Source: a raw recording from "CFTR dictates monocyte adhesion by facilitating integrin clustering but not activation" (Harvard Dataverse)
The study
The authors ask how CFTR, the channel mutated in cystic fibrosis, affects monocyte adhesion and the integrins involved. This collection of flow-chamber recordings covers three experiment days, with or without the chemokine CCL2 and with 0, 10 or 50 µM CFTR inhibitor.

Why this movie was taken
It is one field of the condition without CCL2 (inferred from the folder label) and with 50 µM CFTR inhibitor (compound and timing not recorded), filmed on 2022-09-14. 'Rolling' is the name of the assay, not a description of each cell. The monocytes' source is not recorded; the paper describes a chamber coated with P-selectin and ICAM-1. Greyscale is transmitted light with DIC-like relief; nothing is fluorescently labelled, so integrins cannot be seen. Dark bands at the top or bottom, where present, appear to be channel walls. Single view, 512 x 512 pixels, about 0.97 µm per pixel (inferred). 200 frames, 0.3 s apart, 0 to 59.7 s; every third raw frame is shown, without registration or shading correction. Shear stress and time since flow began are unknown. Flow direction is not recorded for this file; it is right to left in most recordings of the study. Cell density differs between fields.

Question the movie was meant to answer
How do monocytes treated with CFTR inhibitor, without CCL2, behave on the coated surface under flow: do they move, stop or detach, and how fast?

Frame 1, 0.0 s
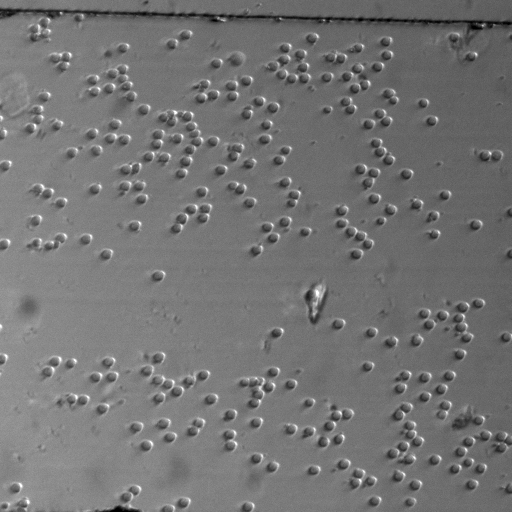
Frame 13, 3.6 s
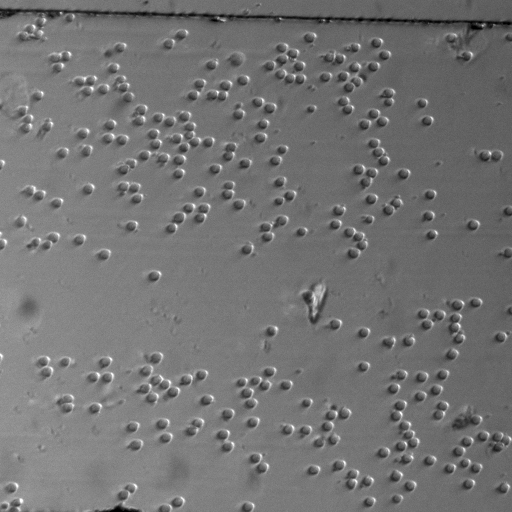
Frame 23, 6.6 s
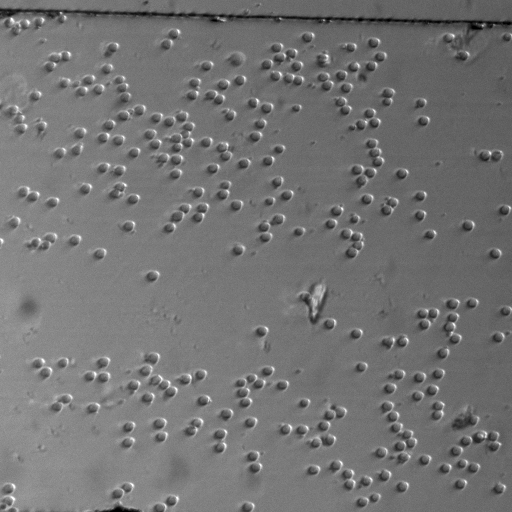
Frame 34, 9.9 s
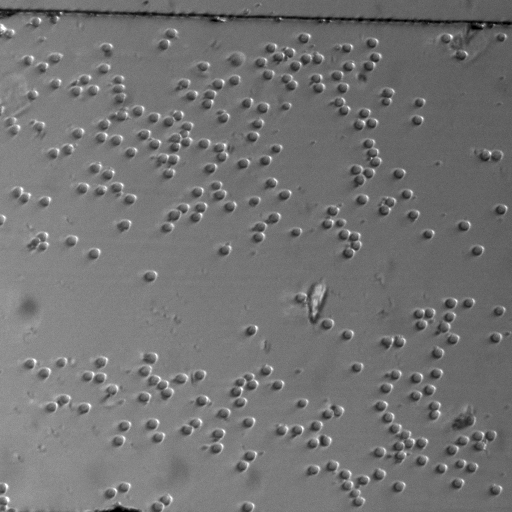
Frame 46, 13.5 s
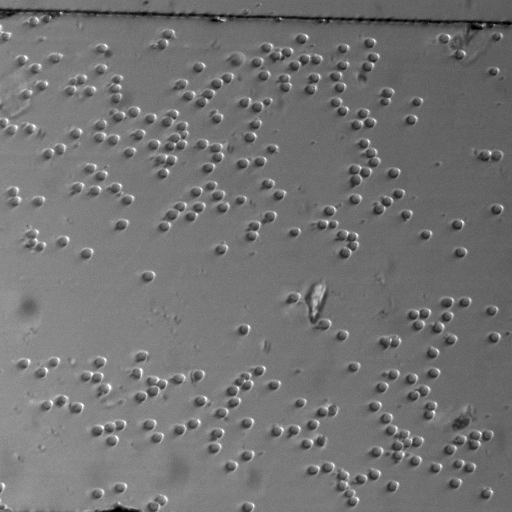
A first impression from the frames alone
In-line pairs turn side by side, and side-by-side pairs then seem to stay together. Frames: the two-cell group starts roughly along the flow (about 10-20 s), becomes oblique by 24.9 s and lies across the flow from 27.6 s; it stays roughly transverse until at least 37 s. The pair that travels about 62 µm together is transverse for most of the movie. The pair near the debris, oriented along the flow, splits abruptly at 33.6-33.9 s. Notes describe trailing cells drawing level but do not link pair orientation with survival. Inference: an in-line trailing cell may be pushed over or around its leader, while side-by-side cells feel equal drag and speeds match. That could explain long-lived pairs without cell-cell adhesion.

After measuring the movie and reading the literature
Trailing rolling monocytes slide around their leaders
In five recordings, when one slowly rolling monocyte caught up with another from behind and the pair turned side by side, the rear cell did most of the sideways moving in 66 of 70 cases; this is a stage of overtaking, and the cells do not lock together at the same speed.

What counts against the original claim comes first. The source paper could not be opened, and no adhesion blockade or shear change was available, so mechanism is untested. Contacts that form during the movie separate equally fast in line and side by side (0.020 vs 0.019 per s), and starting side by side gives no better 24 s survival. Turns into and out of the side-by-side state, 38 and 29, are not distinguishable by count.

The pictures are mostly as described. The dark-spot pair turns from 11 to 83 degrees between 18.9 and 28.5 s, then goes back to oblique. A side-by-side pair travels 62 um in contact. The debris pair is misread: its leader jumps about 47 um downstream and is caught again.

I tracked this movie and four others. Touching pairs are about twice as often side by side as in line here, while pairs 22-30 um apart show no preference; touching pairs favour side by side in 5 of 5 movies, though only slightly in field 4 (0.41 vs 0.35). An untreated field shows it too, so inhibitor is not needed.

Of 187 in-line contacts formed on camera, 70 turned side by side, 18 separated first and 99 were unresolved. In 66 of the 70 the rear cell moved further sideways; 37 passed. Without selecting for turning, the rear cell moved more in 100 of 123, but per distance travelled in only 82 of 123. Turning is thus a stage of overtaking. The pair does not lock: side-by-side touching cells drift past each other as much as cells apart, and in this movie in-line touching cells drift less.

As a test I built ghost pairs from distant cells' motions, kept apart only as frictionless discs. They survive contact about as long as real pairs (24 s: 0.52 vs 0.54 here), so long-lived pairs need no adhesion. A small excess of real side-by-side persistence remains at 6-10 s in 5 of 5 movies, inconsistent at 30 s; weak adhesion is not excluded.

Discs do not explain the turning: by 10 s, 0.47 (CI 0.38-0.56, n=165) against 0.15-0.20. The interval excludes the ghosts in three of five movies. I added the missing crowding test: with no third cell within 16 um, 18 of 43 turned and 2 separated, 0.74 (CI 0.53-0.93) against 0.23.

Smoothing is shared by real and ghost pairs and cannot make turns lasting seconds; top-view projection hides climbing over. The nearest paper opened, PMC3281875, treats drag on cell pairs, not rolling pairs that turn. Multiparticle adhesive dynamics, recalled but unread, may be closer. The claim covers rolling monocytes in five fields of one day.

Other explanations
1. Equal drag and speed matching (the reader's), about 8%. For: side-by-side pairs stay within 15 um slightly more often than ghosts at 6 and 10 s in 5 of 5 movies (main 0.92 vs 0.88, 0.81 vs 0.77; overlapping samples, no significance test). Against: relative drift is not reduced side by side; untreated field is if anything higher at contact (5.17 vs 4.29-4.88). In main it is the IN-LINE touching pairs that drift less (2.67 vs 3.28-3.42), the opposite of the idea. Speed in side-by-side pairs is not detectably changed (+0.17 um/s, CI -0.07 to 0.45).

2. Cell-cell adhesion as main cause of long pairs, about 10%. For: the same excess; at 30 s main 0.50 vs 0.34, untreated 0.22 vs 0.15 and CCL2 0.26 vs 0.16. Against: at 30 s fields 3 and 4 are below ghosts (0.16 vs 0.18; 0 of 4 vs 0.07); at 60 s main 2 of 15 vs ghost 0.17; 37 of 70 turned pairs passed.

3. Geometry and exclusion alone, about 15% as the full account. For: ghosts match survival and show a higher in-line than side-by-side hazard in 4 of 5 movies. Against: they turn too rarely. Ghosts may misrepresent real leaders, which could be cells chosen for pausing.

4. Crowding: contributes at most in part.

5. Detection artefact, under 5%: touching in-line cells could merge in relief images. Against: closest spacing is the same by angle (5th percentile 8.9-9.1 um in main); turning is visible.

6. CFTR inhibition, under 3%: side-by-side excess and trailing-cell deflection also occur in the untreated field.

Rivals overlap, so the figures need not add to 100%.

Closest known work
PMC3281875 (opened, passages only), the nearest opened: flow and drag around an adherent neutrophil and a tumour cell at different relative positions; it notes drag on each of two spheres is below that on an isolated sphere and least when touching. Same: a neighbour's position changes force on a cell near a wall. Different: a mixed pair with an adherent neutrophil; in the passages read, no rolling pairs turning. Left as new relative to it: a count of rolling monocyte contacts turning and passing, who moves, and the comparison with independent-motion ghosts.
PMC13685610 (opened, passages): same group, integrin clustering; nothing on pairs in those passages.
PMC4928115 (not opened, abstract): tether breakage gives a forward microjump. Relevant to the debris-pair leader's jump only.
Lead from memory, not opened: King and Hammer, 2001, 'Multiparticle adhesive dynamics', nearby rolling particles altering each other's velocity and deviation. Searches did not return it; a guessed id was not in the collection. It may be closer than anything opened.

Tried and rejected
Speed matching at side-by-side contact: no reduced relative drift. Orientation as a general determinant of lifetime: weakened, because newly formed contacts show no in-line/side-by-side hazard difference in main (0.020 vs 0.019), the order reverses in field 3 (0.027 vs 0.051) and the CCL2 field (0.014 vs 0.029), and holds only in field 4 (0.079 vs 0.051) and untreated (0.059 vs 0.042). Oblique, not in-line, contacts have the highest hazard in four of five movies. One-way turning: not shown by counts in main. Debris pair as an in-line failure: its leader jumped. Crowding as the cause of turning: not required. Speed changes of leaders and trailers: too few cells (3-12 per movie); leaders in main were slower than when alone (-0.54 um/s, n=6), possibly selection. Processing artefact: positions were smoothed with a 1-frame Gaussian before angles were taken; real and ghost pairs share this, and frames are every third raw frame, unaveraged. It cannot create turns lasting several seconds, but top-view projection hides any climbing of one cell over another, so 'around' versus 'partly over' is not resolved.

